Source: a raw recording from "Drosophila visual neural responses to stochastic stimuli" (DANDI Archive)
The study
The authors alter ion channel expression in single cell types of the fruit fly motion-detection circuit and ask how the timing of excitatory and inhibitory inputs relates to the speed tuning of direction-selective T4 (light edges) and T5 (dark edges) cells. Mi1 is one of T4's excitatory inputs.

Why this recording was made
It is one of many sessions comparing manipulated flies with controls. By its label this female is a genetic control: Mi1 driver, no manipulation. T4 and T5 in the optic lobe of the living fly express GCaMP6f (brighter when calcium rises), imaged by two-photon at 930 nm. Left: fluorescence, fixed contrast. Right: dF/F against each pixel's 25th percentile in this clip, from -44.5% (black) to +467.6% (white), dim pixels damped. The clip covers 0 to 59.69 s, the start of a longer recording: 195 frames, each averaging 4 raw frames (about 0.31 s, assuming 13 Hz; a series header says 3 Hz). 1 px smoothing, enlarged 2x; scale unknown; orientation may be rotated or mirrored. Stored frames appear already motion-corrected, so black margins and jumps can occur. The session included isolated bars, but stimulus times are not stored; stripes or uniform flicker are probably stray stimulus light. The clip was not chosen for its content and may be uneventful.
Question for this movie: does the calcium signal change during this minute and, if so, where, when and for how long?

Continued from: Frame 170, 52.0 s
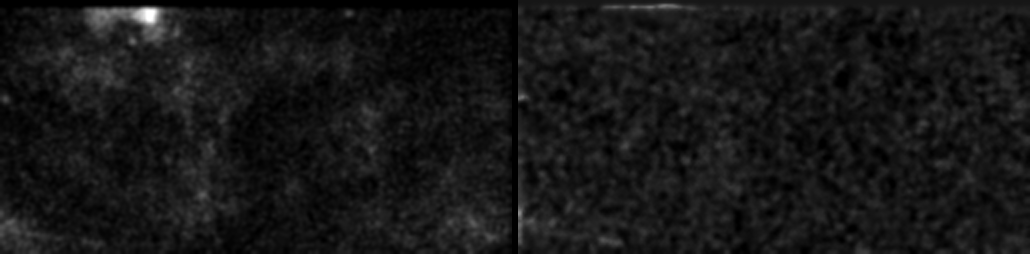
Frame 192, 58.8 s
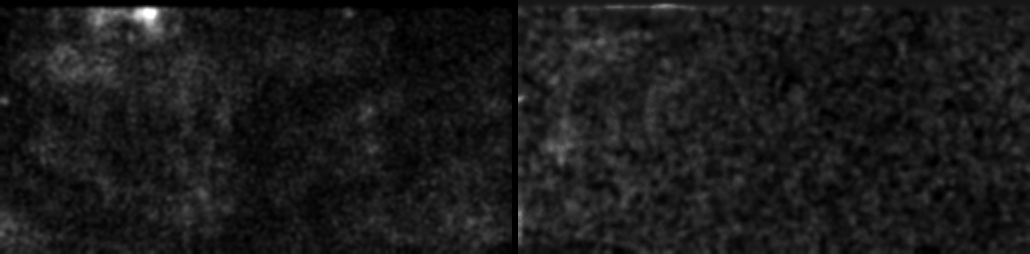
T4 and T5 cells stay near calcium baseline from 52.0 to about 57.2 s, then many processes in the near half brighten, ending the quiet stretch. By 57.5 s a compact patch near the lateral edge is raised, with a much fainter one deeper in. By 58.8 s the first has largely faded, the deeper area is stronger, and GCaMP6f is modestly up along patchy, curved bands reaching toward mid-neuropil. Mean fluorescence of the near half rises about 20% by 58.8 s, while the far half lifts later and less, so uniform stray light cannot explain the onset.

This is the third such rise, after those at 8.0 and 32.6 s, each about 24.6 s apart, and it starts in the same lateral arc region and then at the same lateral spot. Other flies of the experiment brighten again at about 57–58 s as well. A repeating visual stimulus is therefore the likely cause, and the shift from the first patch to the deeper one is probably successive activation, although at this spacing a direction cannot be shown. The border line intensifies and the mid-neuropil strands change outline at 57.5 s, so some brain movement may be superimposed.

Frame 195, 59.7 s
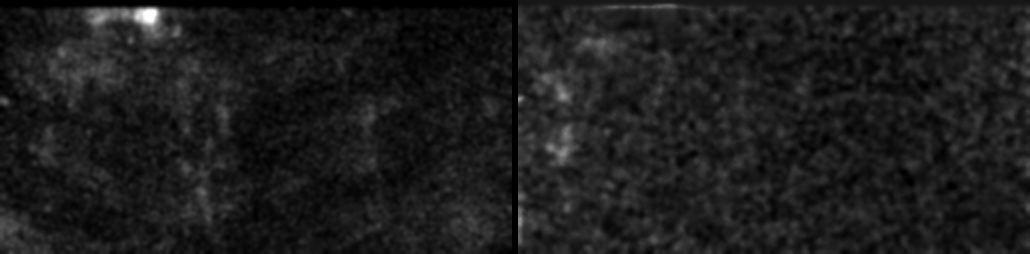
A few T4/T5 processes on the lateral side stay active to the end of the clip, and the broad rise around them is still building: the near half gains a few per cent more, and the far half is now climbing as well, probably with the screen light. The deeper patch from 58.8 s becomes compact and brighter at 59.1 s, holds its site at 59.4 s, and turns into a branched shape by 59.7 s, with a faint raw counterpart. The curved bands toward mid-neuropil fade by 59.4 s. A second patch, barely visible at 59.4 s, then brightens nearby, in the arc region. Local calcium entry into neighbouring processes would do this; changing outlines and sharper strands leave some room for a focus shift. The clip ends before any decay could help decide.

Over the minute, GCaMP6f changes on several scales: local transients of under a second to a few seconds, sites raised for about 15–19 s, and a broad elevation beginning at about 8, 33 and 57 s. Activity sweeps inward at 10.8–12.6 and 23.1–24.6 s and outward at 33.8–35.4 and, weakly, 46.2–47.4 s. These timings recur across flies, so most of the activity is probably visually evoked.

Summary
T4 and T5 combine excitatory and inhibitory inputs; Mi1 and Tm3 make most of the input contacts onto T4 [PMC5435463]. From other work, input timing makes depolarisation, and thus calcium entry, depend on motion direction and speed; GCaMP6f reports the calcium.

Here T4 and T5 followed what looks like a repeating visual stimulus. The near half brightened from about 8, 33 and 57 s, some 24.6 s apart, stayed raised for much of the time between, and dimmed until about 28 s and again from 45.5 to 52 s. Its mean fluorescence rose about 75% by 12 s and about 50% by 35 s. The far half rose less, equally in dim and bright tissue, as stray screen light would; the near half's extra signal along strands and patches probably includes calcium.

On top of this, activity swept inward at 10.8–12.6 s and 23.1–24.6 s, then outward at 33.8–35.4 s and, weakly, at 46.2–47.4 s. A deep mid-neuropil cluster was active at 9.5–12 s and again at 33.8–34.5 s, and another group from 24.6 to about 28 s. One lateral site was raised at about 8–24 s, 33–52 s and from 57.5 s. Brain movement altered many outlines but does not explain the order or the recurrence.

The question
Yes. The signal changes broadly and locally. Broad rises begin at about 8, 33 and 57 s in the near half and outlast the motion-like sweeps by many seconds; local transients last from under a second to about 3.5 s, and a few sites stay raised for 15–19 s. Quiet stretches are 0–7.7, 28.3–32.3 and 52–57.2 s. Five other recordings from this experiment, opened for comparison, include four controls and one fly with altered Mi1. Most share the rise times, and several show sweeps at the same times and in the same direction across the image. This makes visual drive very likely, although the stimulus itself is not stored. How much of the broad plateau is screen light and how much is calcium remains open. The clip says nothing about T4 or T5 speed tuning. Times assume 13 Hz imaging.

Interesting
1. The sweeps reverse from inward to outward between the first and second cycles, and each cycle has one sweep as the field brightens and another around or before the time it dims. This would fit bright and then dark edges moving one way, then the other. The deep cluster responded only at the two brightening sweeps, and the lateral strip stood out only at 23.1–23.7 s, so the first may be T4 and the second T5, since T4 prefers light increments and T5 decrements [PMC5582866]. Low to moderate confidence. Test: align to the stimulus log and image T4-only and T5-only lines.

2. The near half holds an elevation for over 12 s after each bright onset. Sustained calcium in T4 and T5 during steady light would be notable, but stray light and out-of-focus signal compete. Low confidence. Test: record with the screen on and the laser off, and co-express a calcium-insensitive red marker.

3. The lateral site stays raised for 15–19 s in two cycles and starts again in the third, then fades over seconds. It may receive sustained light-driven input; equally, a stimulus-locked focus shift could hold a brighter profile in the plane. Low to moderate confidence in activity. Test: image several planes and repeat in darkness.

